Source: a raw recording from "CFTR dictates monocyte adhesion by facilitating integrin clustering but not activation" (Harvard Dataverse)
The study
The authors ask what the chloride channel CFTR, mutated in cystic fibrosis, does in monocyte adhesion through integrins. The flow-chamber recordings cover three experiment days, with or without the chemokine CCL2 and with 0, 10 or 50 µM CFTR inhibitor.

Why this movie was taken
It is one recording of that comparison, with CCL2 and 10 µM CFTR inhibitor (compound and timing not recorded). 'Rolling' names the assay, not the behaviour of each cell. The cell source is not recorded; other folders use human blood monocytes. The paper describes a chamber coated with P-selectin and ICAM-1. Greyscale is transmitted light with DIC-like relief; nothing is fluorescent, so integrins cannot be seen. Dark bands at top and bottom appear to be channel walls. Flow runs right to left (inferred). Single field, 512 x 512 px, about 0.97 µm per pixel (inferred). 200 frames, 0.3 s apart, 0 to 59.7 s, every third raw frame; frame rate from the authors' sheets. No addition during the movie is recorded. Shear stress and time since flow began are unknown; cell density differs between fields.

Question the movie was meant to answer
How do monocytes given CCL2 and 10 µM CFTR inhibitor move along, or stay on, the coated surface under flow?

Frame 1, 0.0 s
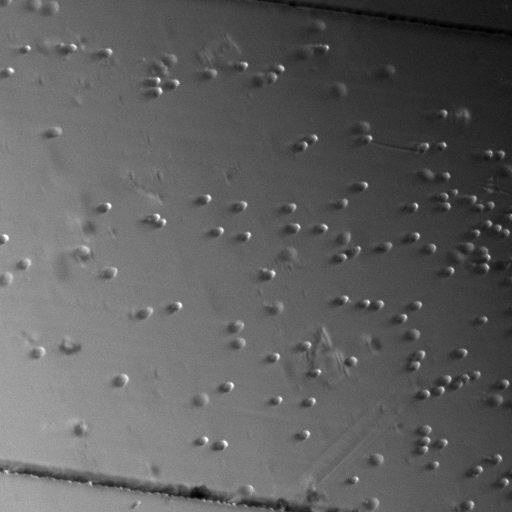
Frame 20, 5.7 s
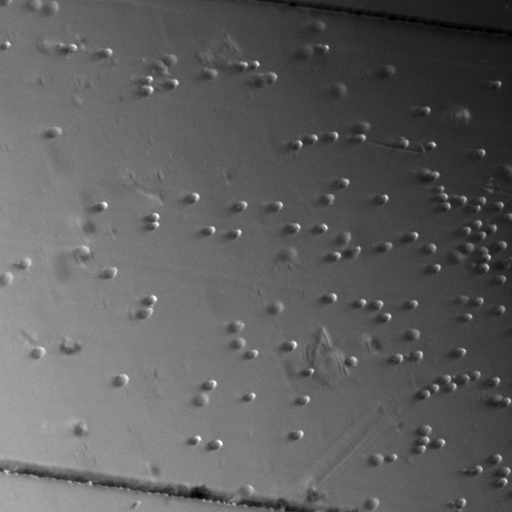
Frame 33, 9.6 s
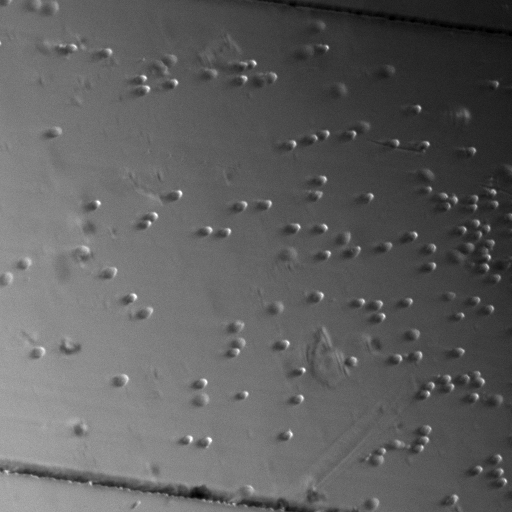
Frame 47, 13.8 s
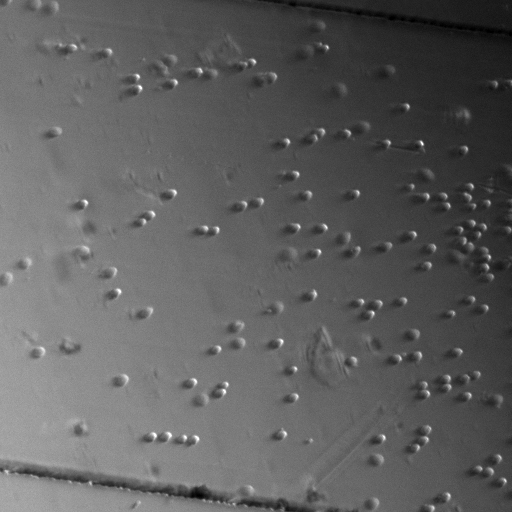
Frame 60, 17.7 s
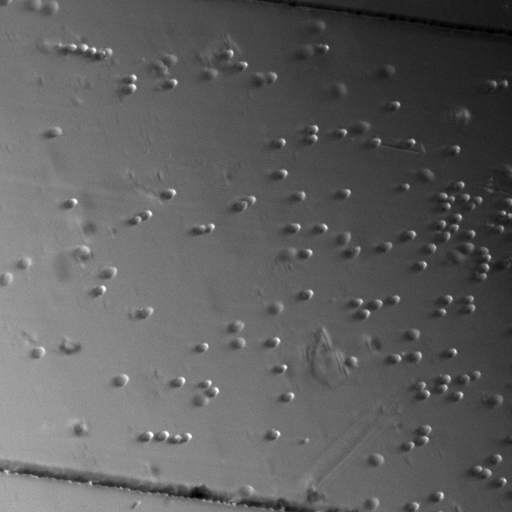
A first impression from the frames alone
Some monocytes roll for the whole minute at almost constant slow speed, without arresting or speeding up, beside cells that never move. In the frames, the two rollers can be followed from 0 to about 59 s. Each covers roughly 90-105 µm in small, similar increments (about 1.5-2 µm/s), with no clear trend towards stopping. Other monocytes in the same field keep exactly the same place throughout. Chemokine-triggered arrest is known to occur within seconds of contact, so a minute of steady rolling suggests a stable state rather than a waiting period. Inference: these cells may be a distinct class, such as monocytes with little CCR2 (non-classical monocytes are known to carry little), cells whose integrins stay at an intermediate activation step under the CFTR inhibitor, or cells with no ICAM-1 within reach. The notes describe mixed behaviour but not a possible two-population split with little conversion.

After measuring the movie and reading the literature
Long-rolling monocytes are probably cells not yet stopped
With a chemokine and a CFTR blocker, some monocytes roll for a whole minute beside stationary ones, but cells without chemokine roll the same way and some rollers do stop, so no special class of permanent rollers is shown.

Monocytes roll on P-selectin and stop when a chemokine switches on their integrins. The first reader saw cells rolling for a full minute despite CCL2 and asked whether they form a class of their own.

The cause could not be tested: no receptor or integrin was labelled, and one day with two fields per condition cannot separate drug from chamber.

The rolling itself is seen. The field does not drift. The two named cells travel about 107 and 93 um at 1.80 and 1.56 um/s. Of 83 tracks lasting at least 54 s, 31 roll, 49 stay still and 3 are between. 'Almost constant' is generous: the upper cell varies sevenfold between 3-s windows and slows in the second half. Such jerkiness is common in vehicle cells too.

The split is not strict. In this field 23 of 135 rolling tracks stop, 0.42 per minute, and several stops were checked by eye. At that rate about 69% of identical cells would still roll after 54 s, so a minute of rolling does not mark a special cell. Vehicle cells roll the same way and almost never stop: 7 stops in 206 minutes of rolling. Many stationary cells here are flatter and fainter than rollers, and 49 of the 72 cells stopped at the end sit where a stopped cell was at the start. The two groups differ at least partly in history.

Several results go against a simple account. First, the inhibitor's role is not shown. Rollers stop faster with CCL2 alone, but only near other cells; isolated ones stop 3 times in 14.3 minutes there, no more often than with inhibitor (29 in 53 minutes). Second, in this field the chance of stopping falls with time already rolled, even after adjustment, and only 3 of 74 near-complete tracks switch state outright, as a hidden non-responding group would produce. Field 1 shows the opposite age trend, but its flow was disturbed at 21-23 s and stopping rose afterwards. CCL2-only fields show no significant trend after adjustment. Third, flow-aligned lanes with CCL2 alone leave uneven coating open.

Thinning the frames again leaves the stopping rate unchanged, so excerpting is an unlikely cause; but 60 s is too short to call any roller permanent.

The source abstract reports that impaired CFTR reduces monocyte adhesion; the paper could not be opened. That only a fraction of leukocytes stops on a chemokine surface is stated in PMC1839892. I judge the observation ordinary: slow, incomplete arrest, about 70%; a refractory class, about 12%.

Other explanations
1. Distinct non-responding subset, e.g. CCR2-low monocytes (about 12%). For: falling hazard here; conversions rare within full tracks (3 of 74); isolated rollers with CCL2 alone also seldom stop, as a subset present in every chamber would. Against: opposite age trend in field 1; one stopping rate already predicts most long rollers. Test needed: CCR2, CD14, CD16 labels; cannot be run.
2. Integrins held at an intermediate step (about 10% as a distinct stable state). For: mean rolling somewhat slower than vehicle (1.64 and 1.28 against 1.96-2.00 um/s). Against: shear not recorded, too few CCL2-only rollers, and the source abstract reports a clustering rather than activation defect. Test needed: conformation reporters; cannot be run.
3. Patchy coating (about 10-15%). For: CCL2-only cells lie in flow-aligned lanes, and isolated rollers outside crowds rarely stop there. Against, in this field: arrests occur in all thirds (0.61, 0.26, 0.43/min). Coating not imaged.
4. Neighbour-driven stopping. Strong in CCL2-only fields (4.14 and 2.84/min near, 0.36 and 0.00 isolated); weak or absent with inhibitor (0.51 against 0.33; 0.75 against 0.83). It shapes which cells stop, and explains much of the apparent CCL2-only excess.
5. Artefact. Drift and duplicate frames are excluded. The movie is every third raw frame; thinning it again leaves the rate at 0.43/min, so excerpting is unlikely to create it. Crowded tracks can break or swap identity, in either direction. The 60-s excerpt means 'permanent' is untestable.

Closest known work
Nearest opened: PMC1839892 (passages), a model of leukocyte rolling and arrest. It states that with chemokine only a fraction of a population adheres firmly and that rolling is jerky and stop-and-go; it cites human monocytes on P-selectin + VCAM-1 with GRO-alpha counted as rolled or adhered in 30-s recordings, arrest within a few seconds. Same: rollers and arrested monocytes coexist on a chemokine surface. Differs: other chemokine and ligand, no CFTR inhibitor. Left as new: only per-cell stopping rates with CCL2 and CFTR inhibitor, not a new behaviour.
PMC11760921 (source): not openable; abstract via the record.
PMC13685610 (passages), same group: CFTR-deficient monocytes cluster integrins poorly, and clustering is essential for rolling to firm adhesion. Differs: actin cortex.
PMC3392659 (passages): intermediate-affinity integrin slows rolling, chemokine completes arrest.
PMC3983478 (passages): overview of arrest chemokines.
No paper found on rolling persistence by CCR2 or subset (titles and abstracts only).

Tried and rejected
A first arrest/release count let states flicker and was inflated in field 1 by a disturbance at 21-23 s; replaced by a first-arrest measure that skips 15-30 s there. Even so, field 1 stops faster after the disturbance (1.33/min) than before (0.48), so its rate is not a clean replicate. My first reading, that the order of stopping rates shows partial block by the inhibitor, was withdrawn because isolated cells do not show it. Using shares of full-length rollers against a fixed subset was also withdrawn, because earlier-stuck cells inflate the denominator. Blurred stationary cells on the opposite wall: their larger, flatter look and abundance with CCL2 alone favour spread cells, but focal depth was not measured. Stable individual speed as a sign of a class was rejected: half-to-half r is 0.71-0.81 in vehicle and 0.65 here. Vehicle field 3 was analysed only after its image shift.

